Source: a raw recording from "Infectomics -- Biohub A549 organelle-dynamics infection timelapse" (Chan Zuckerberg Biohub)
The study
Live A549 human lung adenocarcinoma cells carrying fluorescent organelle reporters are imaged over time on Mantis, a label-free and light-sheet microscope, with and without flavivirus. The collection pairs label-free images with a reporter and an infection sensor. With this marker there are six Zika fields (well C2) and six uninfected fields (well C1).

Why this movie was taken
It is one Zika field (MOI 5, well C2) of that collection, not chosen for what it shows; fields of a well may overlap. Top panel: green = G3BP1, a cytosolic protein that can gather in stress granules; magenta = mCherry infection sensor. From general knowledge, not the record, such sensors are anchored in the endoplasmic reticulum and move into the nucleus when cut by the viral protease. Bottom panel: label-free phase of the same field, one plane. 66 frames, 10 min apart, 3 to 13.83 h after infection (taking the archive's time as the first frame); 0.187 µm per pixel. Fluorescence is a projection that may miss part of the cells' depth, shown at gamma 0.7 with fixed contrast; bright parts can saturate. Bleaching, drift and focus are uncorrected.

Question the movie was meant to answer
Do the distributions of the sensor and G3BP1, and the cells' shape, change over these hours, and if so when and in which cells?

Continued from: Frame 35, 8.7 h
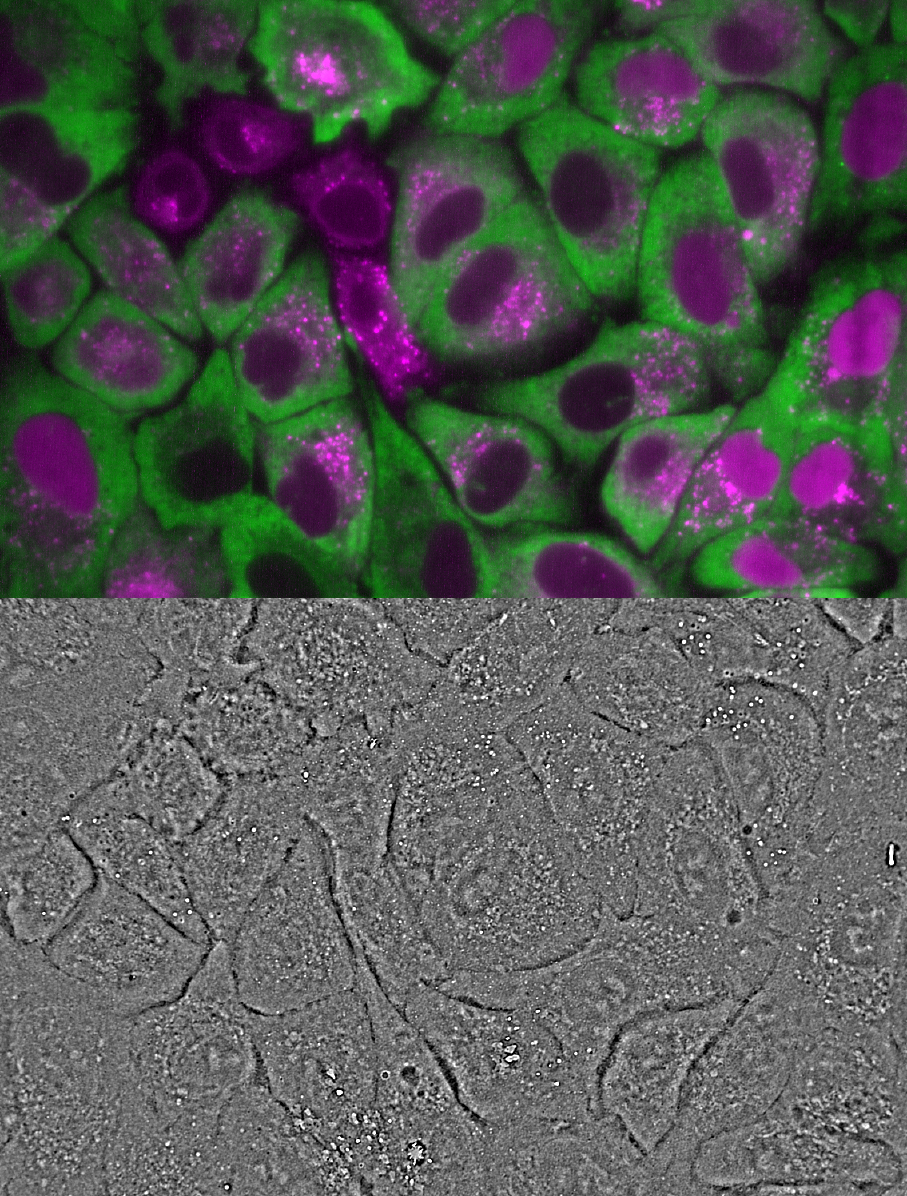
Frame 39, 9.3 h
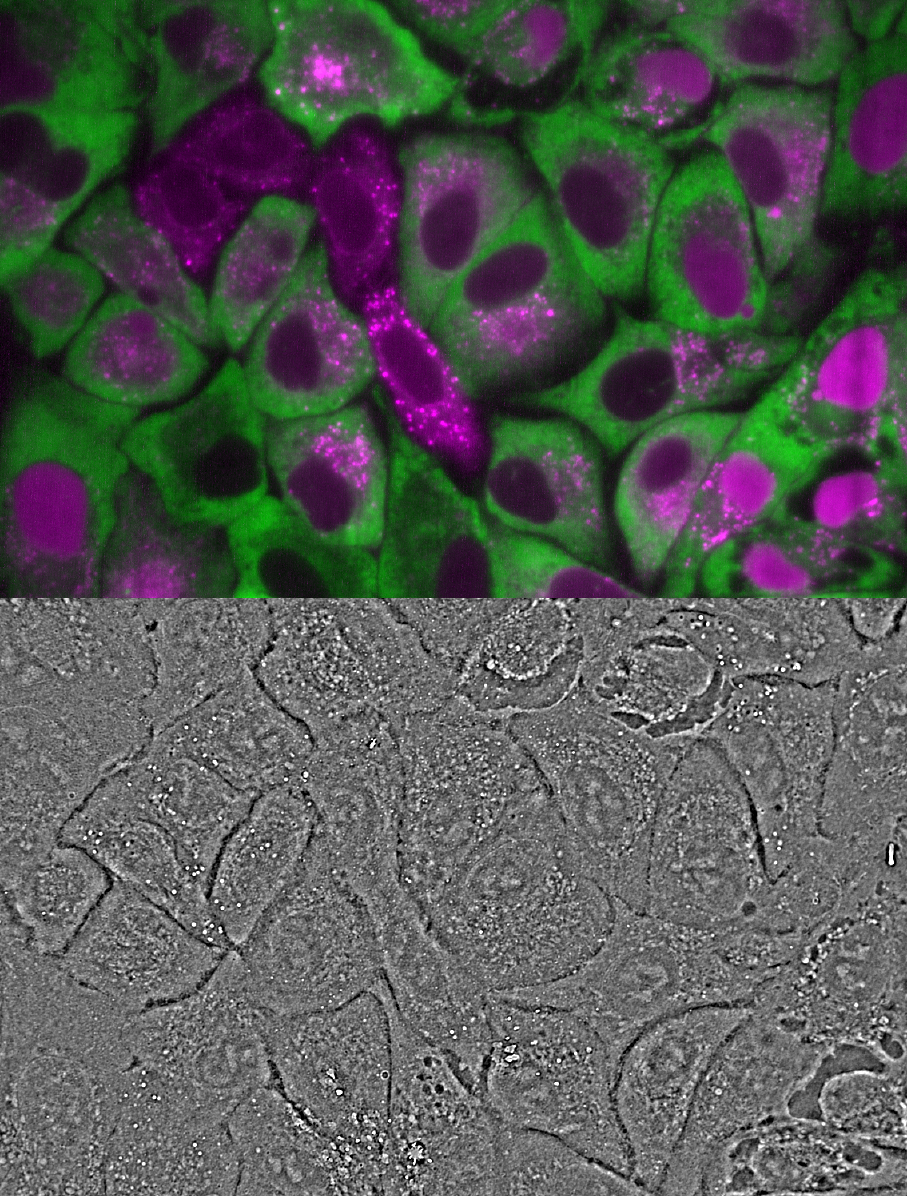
Several cells with sensor-loaded nuclei are now vacuolating, the first clear sign of cell damage in this field. The two upper cells, probably the daughters of the broad upper cell, and the cells at lower right have G3BP1 spread through their cytoplasm at 8.7 h. By 9.0 h dark voids exclude G3BP1 there, and by 9.3 h they enlarge into smooth, sharply bordered compartments in phase, partly wrapping the nuclei. In other Zika-infected human cells, large vacuoles form from swollen endoplasmic reticulum in a paraptosis-like process. That is my leading guess, although swollen endosomes or fluid trapped between retracting cells could look similar.

This pairing strengthens the case for protease cleavage in these cells. It is not absolute: the bright-nucleus cell at far left and the tall cell right of centre show no comparable vacuoles. The upper-left sensor-rich daughters re-spread with dim nuclear interiors, so division alone explains neither change. G3BP1 is displaced by the voids but forms no granules.

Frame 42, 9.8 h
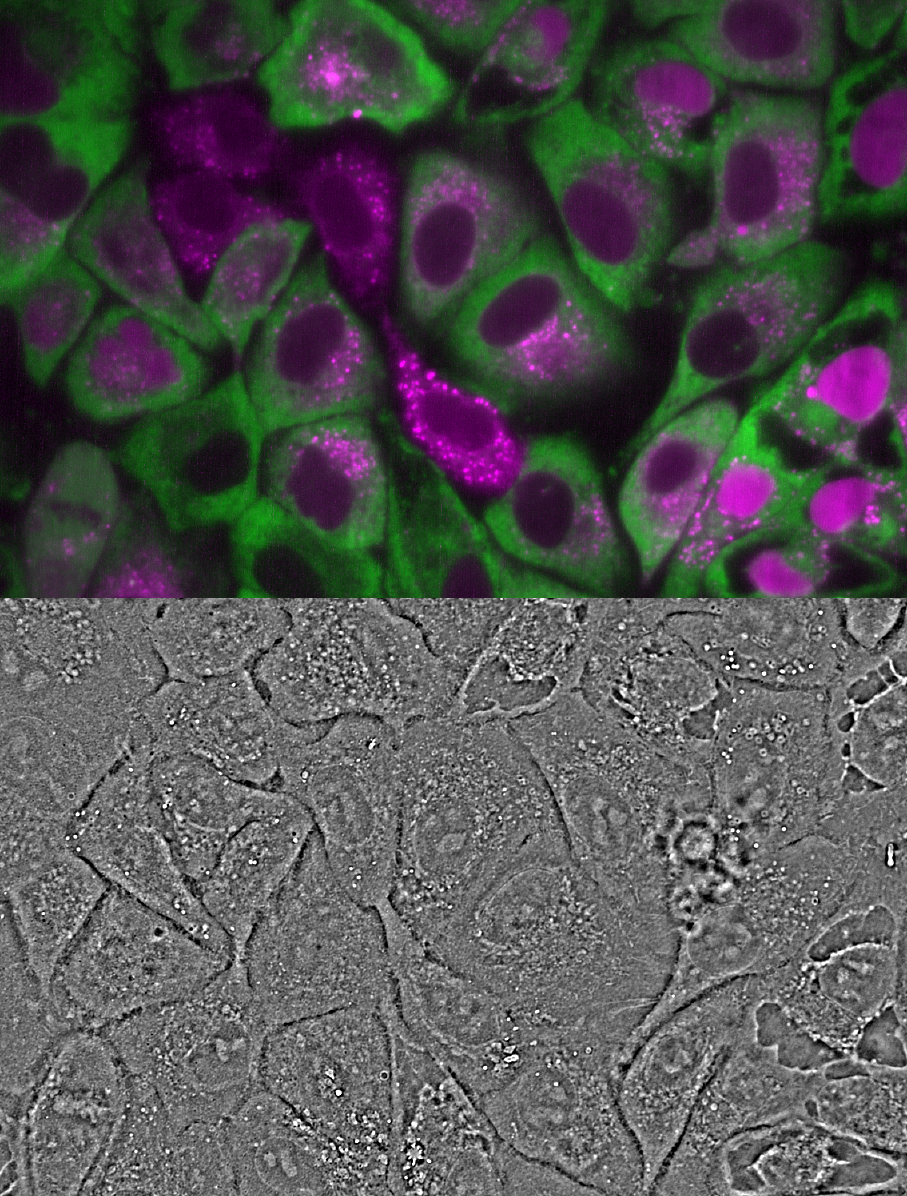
The first cell in this field dies, and it does so without the vacuolation seen elsewhere. The tall cell right of centre is intact at 9.5 h, its nuclear sensor having risen nearly fourfold since 7.0 h without a division. Ten minutes later it has collapsed into a rounded core ringed by phase-bright blebs, with G3BP1 broken into clumps. These are membrane-bound fragments rather than stress granules. By 9.8 h most of its fluorescence has left the imaged depth or been lost, and the cell below has moved up toward its place. Abrupt blebbing suggests apoptosis, though lytic death is possible. The steady sensor rise beforehand makes infection a likely cause, but does not prove it.

Another bright-nucleus cell, at the right edge, now gains peripheral voids. The lower-right voids persist, but those in one upper cell shrink, so swelling is partly reversible or fluid moves between compartments. At lower right, G3BP1 also gathers into a rounded patch beside at least two loaded nuclei, its first lasting redistribution here; this could be a viral compartment or simply thicker cytoplasm between the voids.

The far-left bright-nucleus cell instead enters mitosis: by 9.7 h its nuclear sensor has dispersed, and by 9.8 h it has narrowed around a dark, plate-like band. Nuclear sensor therefore does not predict a single fate.

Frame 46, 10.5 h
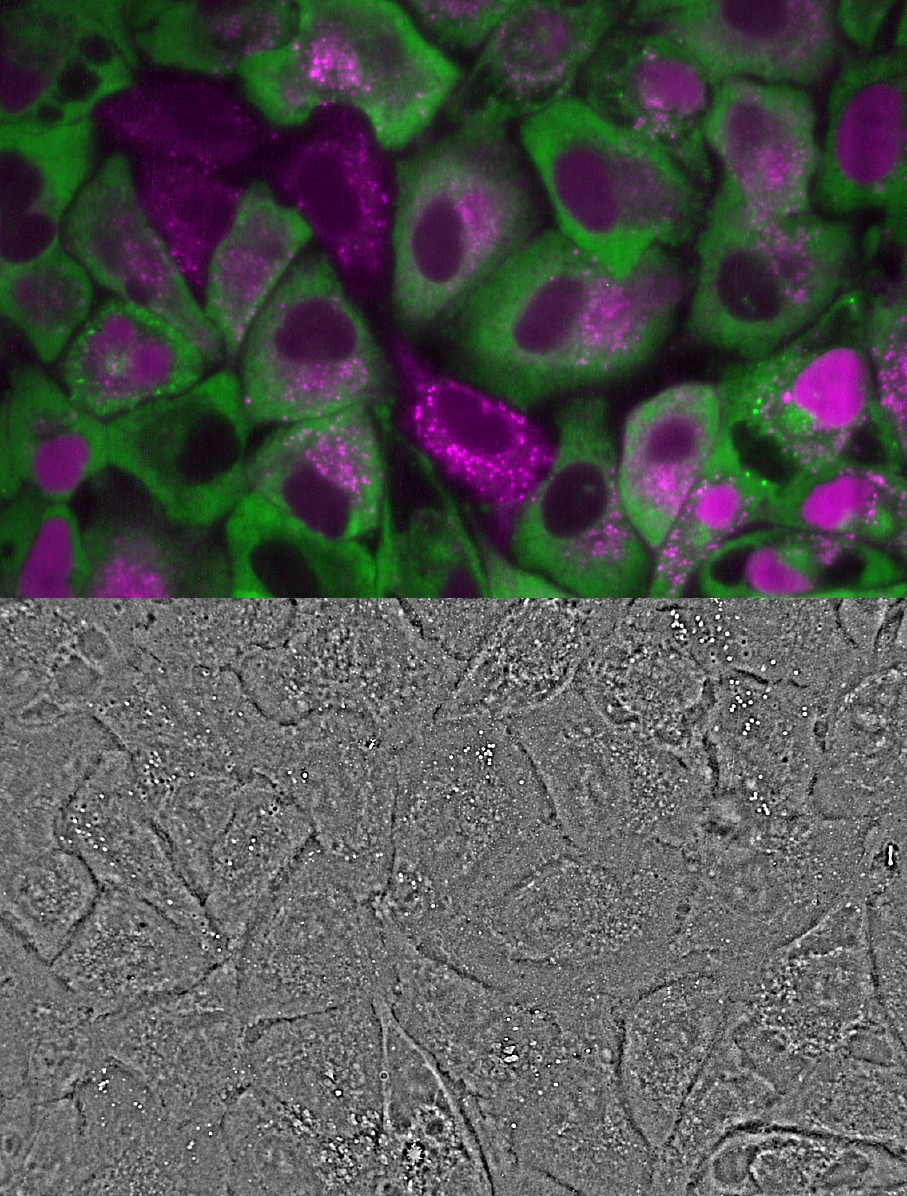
G3BP1 is no longer diffuse everywhere: small bright foci appear in a left-hand cell with sensor over its lobed nucleus by 10.2 h, mostly toward its edge, and in the lower-right cell with the strongest nuclear sensor by 10.3 h. Both still have them at 10.5 h. Most neighbours stay smooth and no sharper than before, so a general focus change is unlikely. These are probably early stress granules, formed when stalled translation releases mRNA that G3BP1 condenses. Double-stranded RNA sensing or endoplasmic reticulum stress could trigger this, but neither is measured here.

G3BP1 also gathers in a second form. The rounded patch beside the lower-right cell's nucleus becomes finely granular, and a similar one begins to form in the hollow of the lobed nucleus. Vacuolation partly reverses: the voids in an upper cell and in the right-edge cell largely close, with cytoplasm refilling the space, while the lower-right voids shrink but remain. New round voids appear in the upper-left corner cell, whose nucleus is only weakly loaded, which loosens the pairing proposed at 9.3 h.

The far-left mitotic cell is replaced by two cells with sensor-filled nuclei, probably its daughters. Neighbours spread across the dead cell's space.

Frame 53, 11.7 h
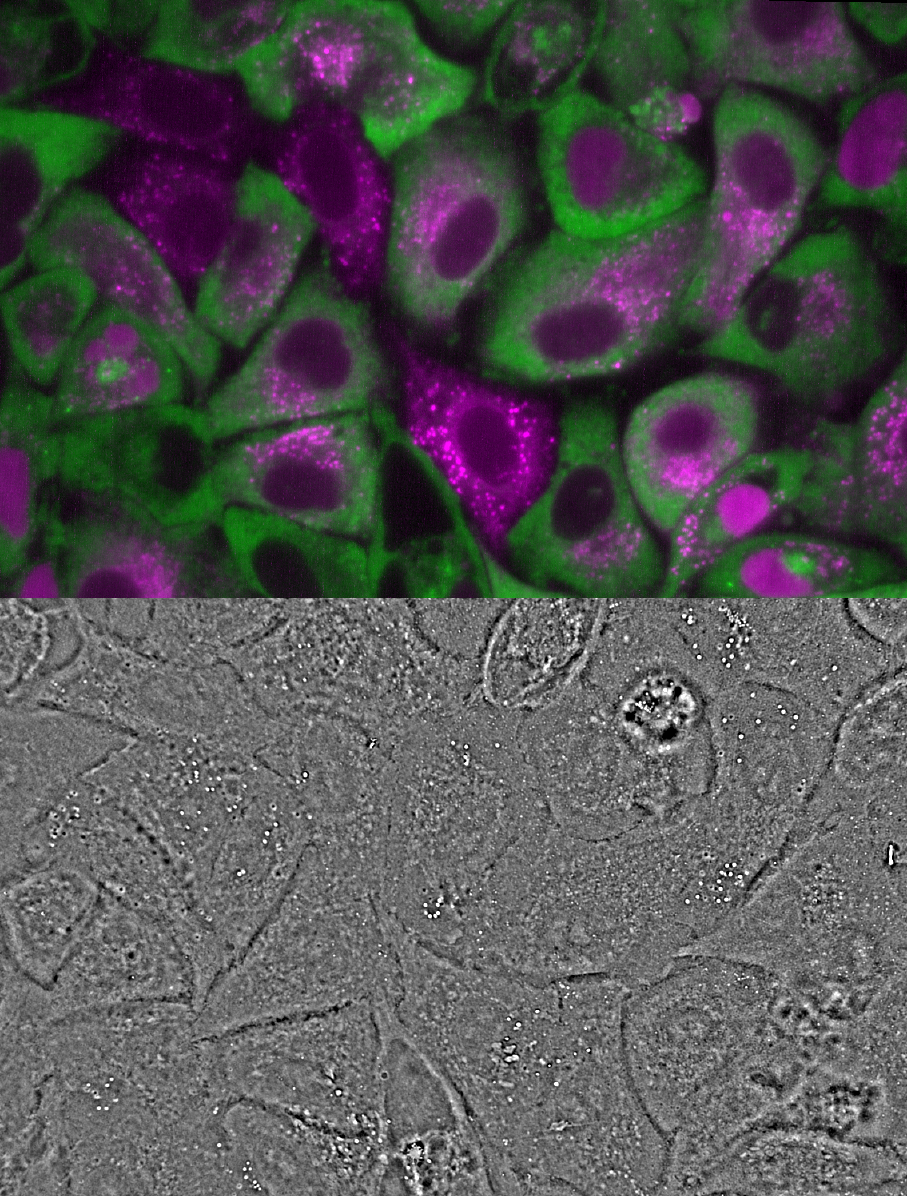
Death now spreads among the cells with sensor-loaded nuclei. An upper cell, probably one of those that vacuolated, rounds by 10.8 h and blebs by 11.0 h. The lower-right cell with the brightest nucleus and G3BP1 foci collapses into fragments by 11.2 h, and its bright-nucleus neighbour by 11.5 h. Blebbing and fragmentation suggest apoptosis, but caspases are not measured. Less loaded neighbours survive, strengthening the link to infection, though void closure at 10.5 h did not mean lasting recovery.

The left-hand speckled cell keeps its peripheral foci through 11.2 h and has lost most of them by 11.5 h, consistent with reversible stress granules, perhaps through resumed translation or viral antagonism. The G3BP1 patch in the hollow of its lobed nucleus persists and strengthens meanwhile, and the patch beside the lower-right survivor's nucleus also brightens. Foci and patches therefore behave differently and are probably different structures. Zika replication compartments can indent nuclei in other cells, so the patches may be viral sites, but that is a guess.

The triangular upper cell's nucleus gains about half again in sensor since 10.5 h without dividing, which favours new cleavage over mitotic loading.

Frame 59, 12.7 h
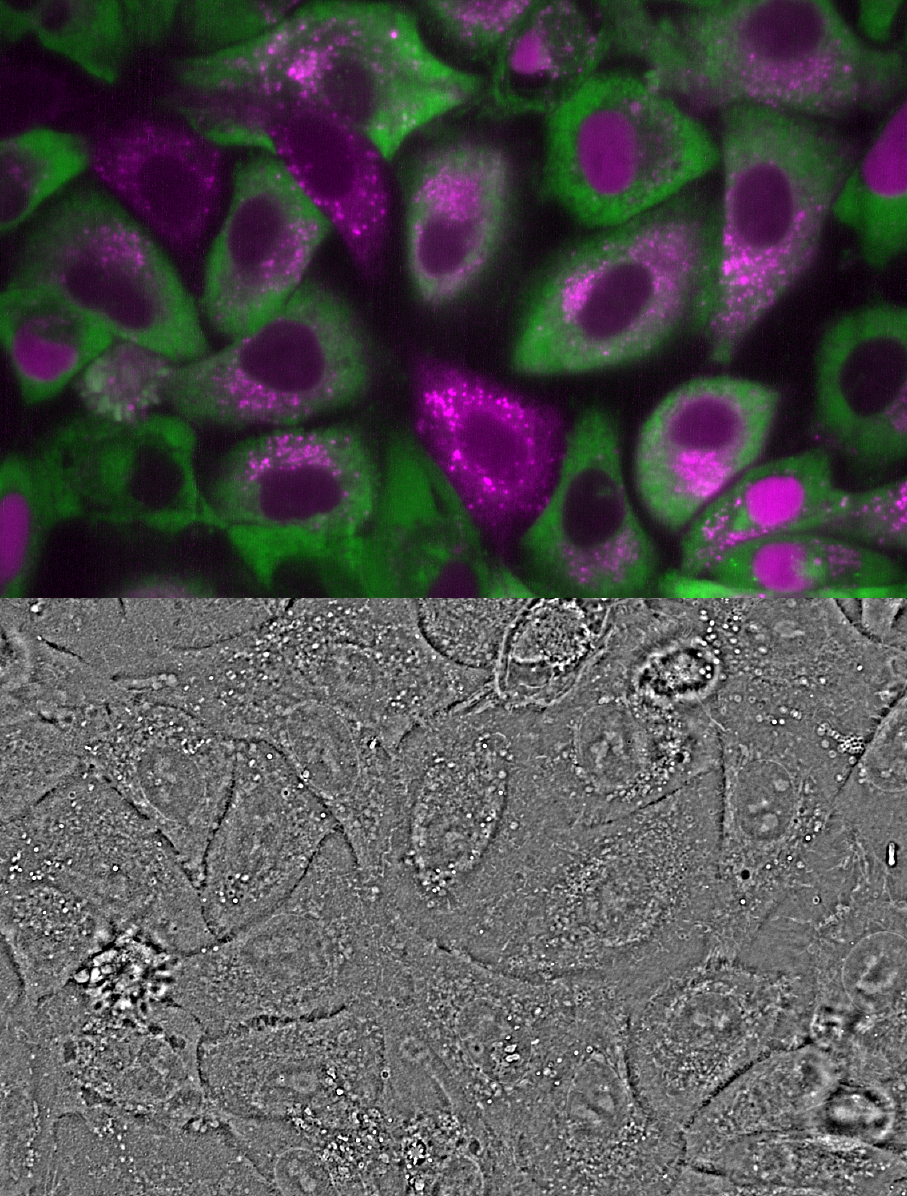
The left-hand cell with the lobed nucleus dies, so losing its peripheral foci at 11.7 h was not recovery. The G3BP1 patch in its nuclear hollow enlarges through 12.3 h, pushing the nucleus into bright lobes around it, then within 10 minutes the cell becomes a phase-bright, blebbed mass. That fits apoptosis, and a growing perinuclear compartment just beforehand remains compatible with a viral site or a collapsing cytoplasm. The comparable patch in the lower-right survivor dims to a finely granular area at 11.8 h but persists in the same place and is brighter again at 12.7 h. The cell above it carries another from about 12.0 h. Persistence at one site makes a chance overlap of cytoplasm less likely, although what the patches contain is unknown. Tiny G3BP1 foci come and go in the survivor.

Nuclear sensor continues to spread without visible division: the triangular upper cell's nucleus gains roughly another half since 11.7 h. A small neighbour of the dying cell now shows a strongly loaded, indented nucleus, though cytoplasm partly covered it before. Continuing protease cleavage is the likeliest cause, but nuclear compaction could contribute.

Several weakly loaded cells also narrow and lose contact, widening gaps around the centre. This may be early cytopathic retraction or ordinary motility, since most still have diffuse G3BP1.

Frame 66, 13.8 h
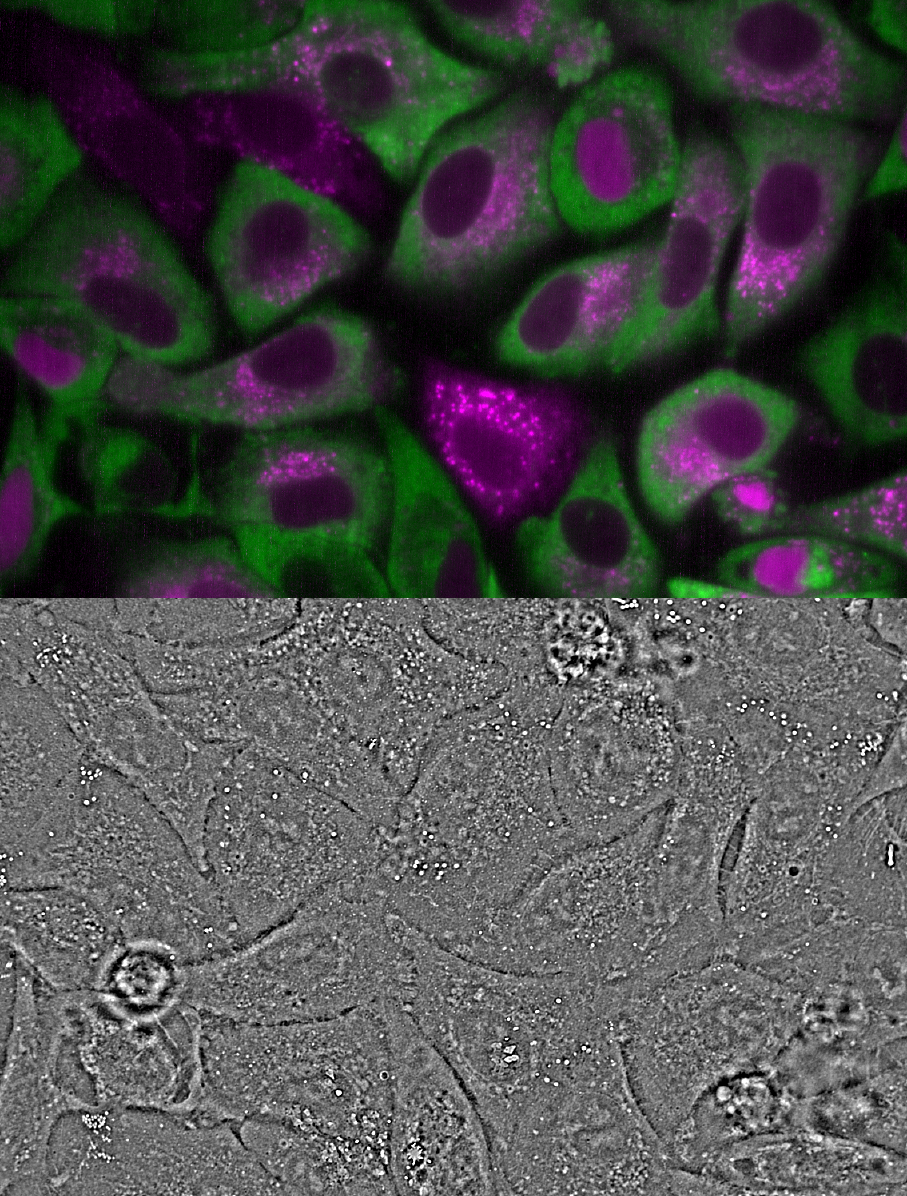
The field splits into two fates: cells with dim nuclei keep cycling while strongly sensor-loaded cells die. The large cell right of centre, which is the lower daughter of the older pair, rounds at 12.8 h, its nuclear area filled with G3BP1 and ringed by sensor puncta. By 13.0 h it is two daughters, which re-spread with dim nuclei. It was born at 3.5 h, so it has completed a cell cycle in 9.3 h by the stated clock. A549 cells double in about 27 h in other work [PMC2657126], so either this cycle is exceptional or the real frame interval is longer than stated. The narrow cell beside it also broadens, so the retraction suspected at 12.7 h was not lasting damage in these two.

The loaded upper cell that phase shows in a round enclosure fragments by 13.3 h. At lower right, one bright-nucleus cell loses its perinuclear G3BP1 patch as small foci appear at 13.0 h, then shrinks and collapses by 13.7 h, its nucleus becoming a compact remnant. Foci again precede death, perhaps as stress granules, but causation is unproven. In the cell below, the patch beside the nucleus strengthens further and small voids open on either side, so a viral site and collapsing cytoplasm both remain possible.

A lower-left cell with little sensor also develops large voids, so damage can occur where the sensor cannot report cleavage.

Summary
These A549 cells keep moving and dividing while a minority develop a damage response, consistent with Zika infection advancing unevenly. At 3 h, G3BP1 is diffuse in the cytosol and the sensor lies mainly in cytoplasmic puncta. Cells round up, divide and re-spread throughout, and by 9.3 h they have largely filled the central gap. If the sensor works as assumed, viral protease frees mCherry for nuclear import. Nuclear sensor first rises at about 6 h in three undivided cells, at far left, lower right and the right edge, and continues in more cells, with or without a division. Vacuoles appear at about 9.0 h, some in sensor-loaded cells, and partly close again. The first death comes at about 9.7 h and more follow from 11 h, with blebbing and fragmentation that suggest apoptosis. G3BP1 gathers in patches beside loaded nuclei by 9.8 h and in small foci from 10.2 h, possibly stress granules. At 13.8 h most nuclei are still dim, a few loaded cells survive, and shrunken remnants mark dead ones.

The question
The answer is yes, in a minority of cells. Nuclear sensor is steady to 5.5 h, then rises about 1.5-fold by 6.2 h and just over twofold by 7.0 h in the far-left and right-edge cells. The tall cell right of centre gains nearly fourfold from 7.0 to 9.5 h without dividing, then dies. The older pair's upper nucleus shows no such rise over the same hours. In an uninfected field at the same contrast, nuclei clearly brighter than their surroundings stay rare, and two uninfected fields sampled through time show no comparable blebbing collapse. Another field of the infected well shows loaded nuclei, foci and deaths. G3BP1 changes later and in fewer cells: voids displace it from about 9.0 h, and patches and foci follow. Shape changes include routine mitotic rounding throughout, then vacuolation and, from 9.7 h, collapse, mainly of loaded cells. Cleavage and infection remain inferred, because mitosis and nuclear compaction also alter nuclear signal. Absolute times also need care: one dim cell completes a whole cycle in 9.3 h by the stated clock, against a doubling time of about 27 h for A549 in other work [PMC2657126], so the frame interval may be longer than stated. The order of events does not depend on this.

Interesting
1. Sensor builds up in the lower-right nucleus before that cell divides, and its daughters' nuclei quickly hold sensor again (7.0–7.5 h; also far left, 9.8–10.5 h). Infected cells can probably still enter and finish mitosis, which redistributes already freed mCherry. Confidence is high for the sequence, moderate for the mechanism. Test: track protease-inhibited and uninfected cells with a chromatin marker, and check the acquisition clock.

2. G3BP1 takes two forms before death: small foci that come and go, and a lasting patch in a nuclear hollow that can enlarge until the cell collapses. The foci could be stress granules; the patches could be viral replication sites or collapsing cytoplasm. Confidence is moderate for the sequence, low for identity. Test: stain for TIA1, double-stranded RNA and NS3, and add cycloheximide, which should dissolve stress granules.

3. Voids can close before a cell dies, and they also arise in cells with weak or little sensor. Zika is known to produce vacuoles derived from the endoplasmic reticulum [PMC6971992], but fluid trapped between cells could look similar. Confidence is high for the voids, low for their origin. Test: image an ER-lumen marker with extracellular dye, alongside uninfected cells.

